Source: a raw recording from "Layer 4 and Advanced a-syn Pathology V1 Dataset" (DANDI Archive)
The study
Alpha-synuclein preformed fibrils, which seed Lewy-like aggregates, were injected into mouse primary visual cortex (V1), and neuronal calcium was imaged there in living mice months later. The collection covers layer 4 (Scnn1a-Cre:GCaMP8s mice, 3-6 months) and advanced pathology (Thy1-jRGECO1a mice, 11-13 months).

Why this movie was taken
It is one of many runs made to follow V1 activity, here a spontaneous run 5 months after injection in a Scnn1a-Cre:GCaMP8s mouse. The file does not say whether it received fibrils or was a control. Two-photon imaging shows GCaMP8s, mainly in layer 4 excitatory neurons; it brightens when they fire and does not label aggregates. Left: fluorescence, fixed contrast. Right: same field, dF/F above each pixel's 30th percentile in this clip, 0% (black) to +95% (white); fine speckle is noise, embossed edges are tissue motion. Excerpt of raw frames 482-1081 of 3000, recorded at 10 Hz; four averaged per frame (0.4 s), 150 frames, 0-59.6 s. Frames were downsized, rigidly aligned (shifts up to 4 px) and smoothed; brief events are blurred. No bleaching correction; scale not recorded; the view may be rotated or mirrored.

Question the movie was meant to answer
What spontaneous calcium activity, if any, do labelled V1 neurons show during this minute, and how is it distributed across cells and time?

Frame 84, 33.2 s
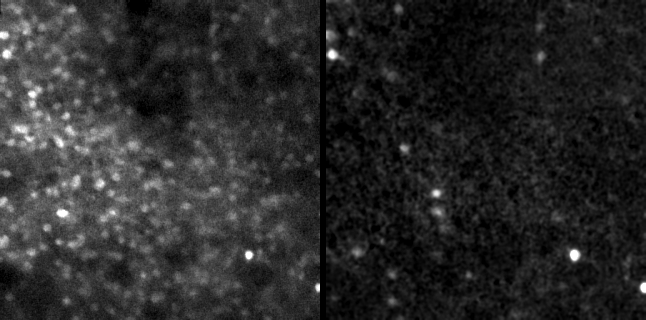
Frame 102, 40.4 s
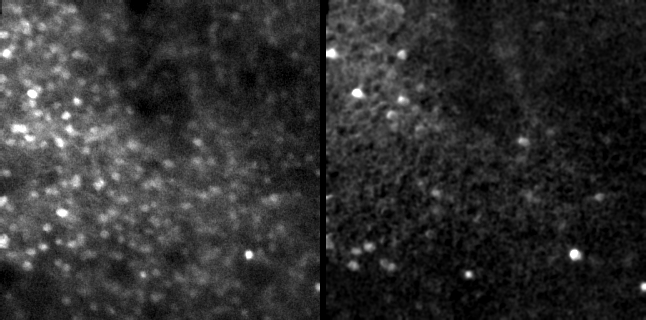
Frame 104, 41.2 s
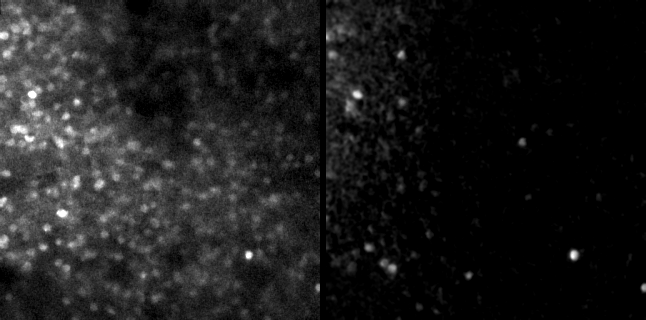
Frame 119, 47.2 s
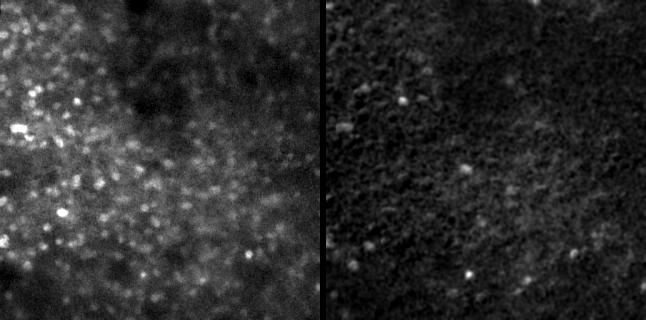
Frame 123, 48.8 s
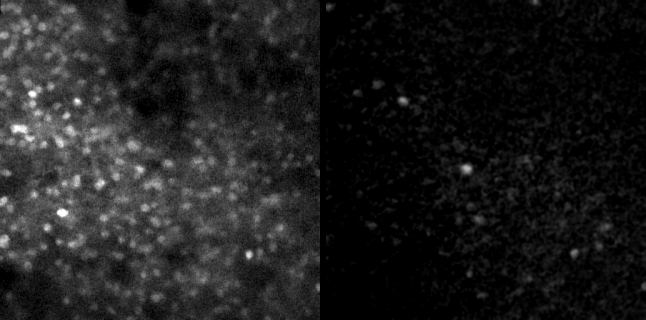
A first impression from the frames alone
The same four distant neurons appear to form a recurring co-active set at about 35-40 s and again at 57.6-59.6 s. Seen: the strongest signals at 35.6-40.4 s come from these four somata. Most are weak or near baseline around 44-50 s, apart from the soma beyond the lower cluster, which fires at 45-47 s. All four are elevated together again at 57.6-59.6 s. Onsets are staggered by seconds, so this is not one synchronous event. The notes follow each cell separately and do not point out the repeated combination. Known: cortical neurons can be reactivated in repeating groups through shared input or recurrent connections. Inference: distant layer 4 cells may share a slow drive, thalamic or state-linked. A return of the focal plane to the same depth, or chance overlap of long bouts in a few very active cells, could also give this match.

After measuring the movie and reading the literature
Four distant neurons brighten together twice in a minute
In one minute of spontaneous activity in mouse visual cortex, the same four widely spaced neurons were the brightest of 63 active cells on two occasions about 20 seconds apart, but two repeats, which do not survive every control, are too few to tell a linked group from chance overlap or a slow shared change.

First, what went against the idea: the needed test, all 3000 raw frames with running, pupil and depth signals, cannot be run here. Within this minute the repeat disappears at a stricter activity threshold and after removing six components of inactive tissue.

The description itself holds. Four somata, 75-390 panel pixels apart, are near baseline for most of the first 28 s (B has a brief event, C a weak start), rise by about 75-85% near 35-40 s, fall, and rise again by about 46-74% at the end. They are the top 4 of 63 active somata in both windows, jointly on in two epochs only, and the same cells by position. B's separate bout and the staggered onsets are as described. Two corrections: C and D do not return fully to baseline, and C's plateau is display clipping.

Is it a unit? Shifting these four alone makes the pattern look rare (P 0.0003), but they were picked because they matched. Allowing for choice, equally correlated four-sets appear in most shifted datasets, a repeated top-4 or top-5 set in 4%, and strict repeats sit at P 0.03-0.07 except at the strictest threshold, where there are none. The lowest figure, P 0.005, comes from a statistic designed afterwards.

Focus is not dismissed. Components of inactive tissue, some resembling displacement, track the first epoch closely and regression leaves little of it; the second epoch persists. Time-shifted components remove the repeat in 14-58% of cases, so part of the loss is over-fitting. Image states of the two epochs are not specially alike, which speaks against return to one depth.

Processing: averaging four frames blurs sub-second onsets and rigid alignment leaves tissue distortion; neither would invent 75% rises confined to somata (inference). Excerpting matters more: it truncates the second epoch and limits the count to two.

D then C lead both times. Seconds-long spread suggests slow co-modulation and not fast reactivation (inference). Recurring spontaneous ensembles are known in layer 2/3 visual cortex, slow arousal-linked changes in prefrontal cortex. Treatment is unknown, so nothing follows about alpha-synuclein.

A strict repeat occurs in 1 of 5 other movies, which fails the same regression; the planted control was found in the rest.

Verdict: real co-brightening of 4 cells, twice. Shared slow drive and chance are about equally likely, and focus may shape the first epoch.

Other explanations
(1) Chance overlap of long bouts in very active cells, about 40%. For: bouts fill 21-36% of the clip; a repeated top-4 or top-5 set occurs in 4% of shifted datasets, any of 3-5 in 14%; the looser tests above are null. Against: identical ranking, post hoc margin.
(2) Focus or tissue displacement making or shaping the match, about 15%; strongest for the FIRST epoch. For: components of inactive tissue explain 53-79% of the four traces' variance vs 95% bounds of 46-67% for shifted traces; removing 6 cuts epoch 1 from about 0.8 to 0.02-0.19, and the repeat survives removal of 2 or 3 components but not 1, 4 or 6, whereas it survives 42-86% of removals with time-shifted components, so over-fitting is part of this but not clearly all; several components resemble image displacement (r up to 0.73 with image gradients); inactive somata share some pattern between epochs (r 0.38). Against: epoch 2 remains at 0.32-0.73 after the same regression; image states of the two epochs are not specially alike (r 0.971; with equal-length blocks 0.967-0.974 against 0.967-0.985 across the clip), so a return to one depth is not indicated; 0 and 1 of 184 inactive somata rise by 0.2 or more, though those were selected for not changing. 'Inactive' tissue may also carry real diffuse activity.
(3) Neuropil or field-wide brightening or bleaching, about 2%: local neuropil is nearly flat while somata rise.

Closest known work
Nearest: PMC8376248 (passages opened): recurring spontaneous ensembles in awake mouse visual cortex tested against circular-shift surrogates; same phenomenon and null, but layer 2/3, tracked over days to weeks, no fibrils. Left as new here: only a candidate instance in Scnn1a layer 4 cells. PMC6458908 (passages opened): infraslow firing changes of single neurons tied to arousal; similar time scale, but electrophysiology in medial prefrontal cortex. PMC6737089 (passages opened): spontaneous ensembles in layer 4 and 2/3 of auditory cortex; same layer, other area, faster. PMC8643497 (passages opened): striatal fibril seeding raised whisking-linked correlations in S1, not stationary ones; same pathology class, other area and measure.

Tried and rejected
Top-k search gave 0 hits in four other movies, but missed the planted control there; that absence was discarded for the strict joint-epoch count, whose planted control worked in 6 of 6 movies including the main one. The strict count after regression is hard to read because its shift null also falls to 0, so time-shifted components were used as the control. Residual pair r after regression is 0.25 (P 0.004, not selection-corrected; pairs from -0.17 to 0.58) and is not treated as support. My earlier reading that the two epochs were among the least alike image states was weakened by the equal-length check. Registration tried 6 of 8 orientations at fixed scale; best r 0.154, not credible. The best-correlated four-set (r 0.88) is another, early group ending near 26 s, when image structure also shifts; not pursued.

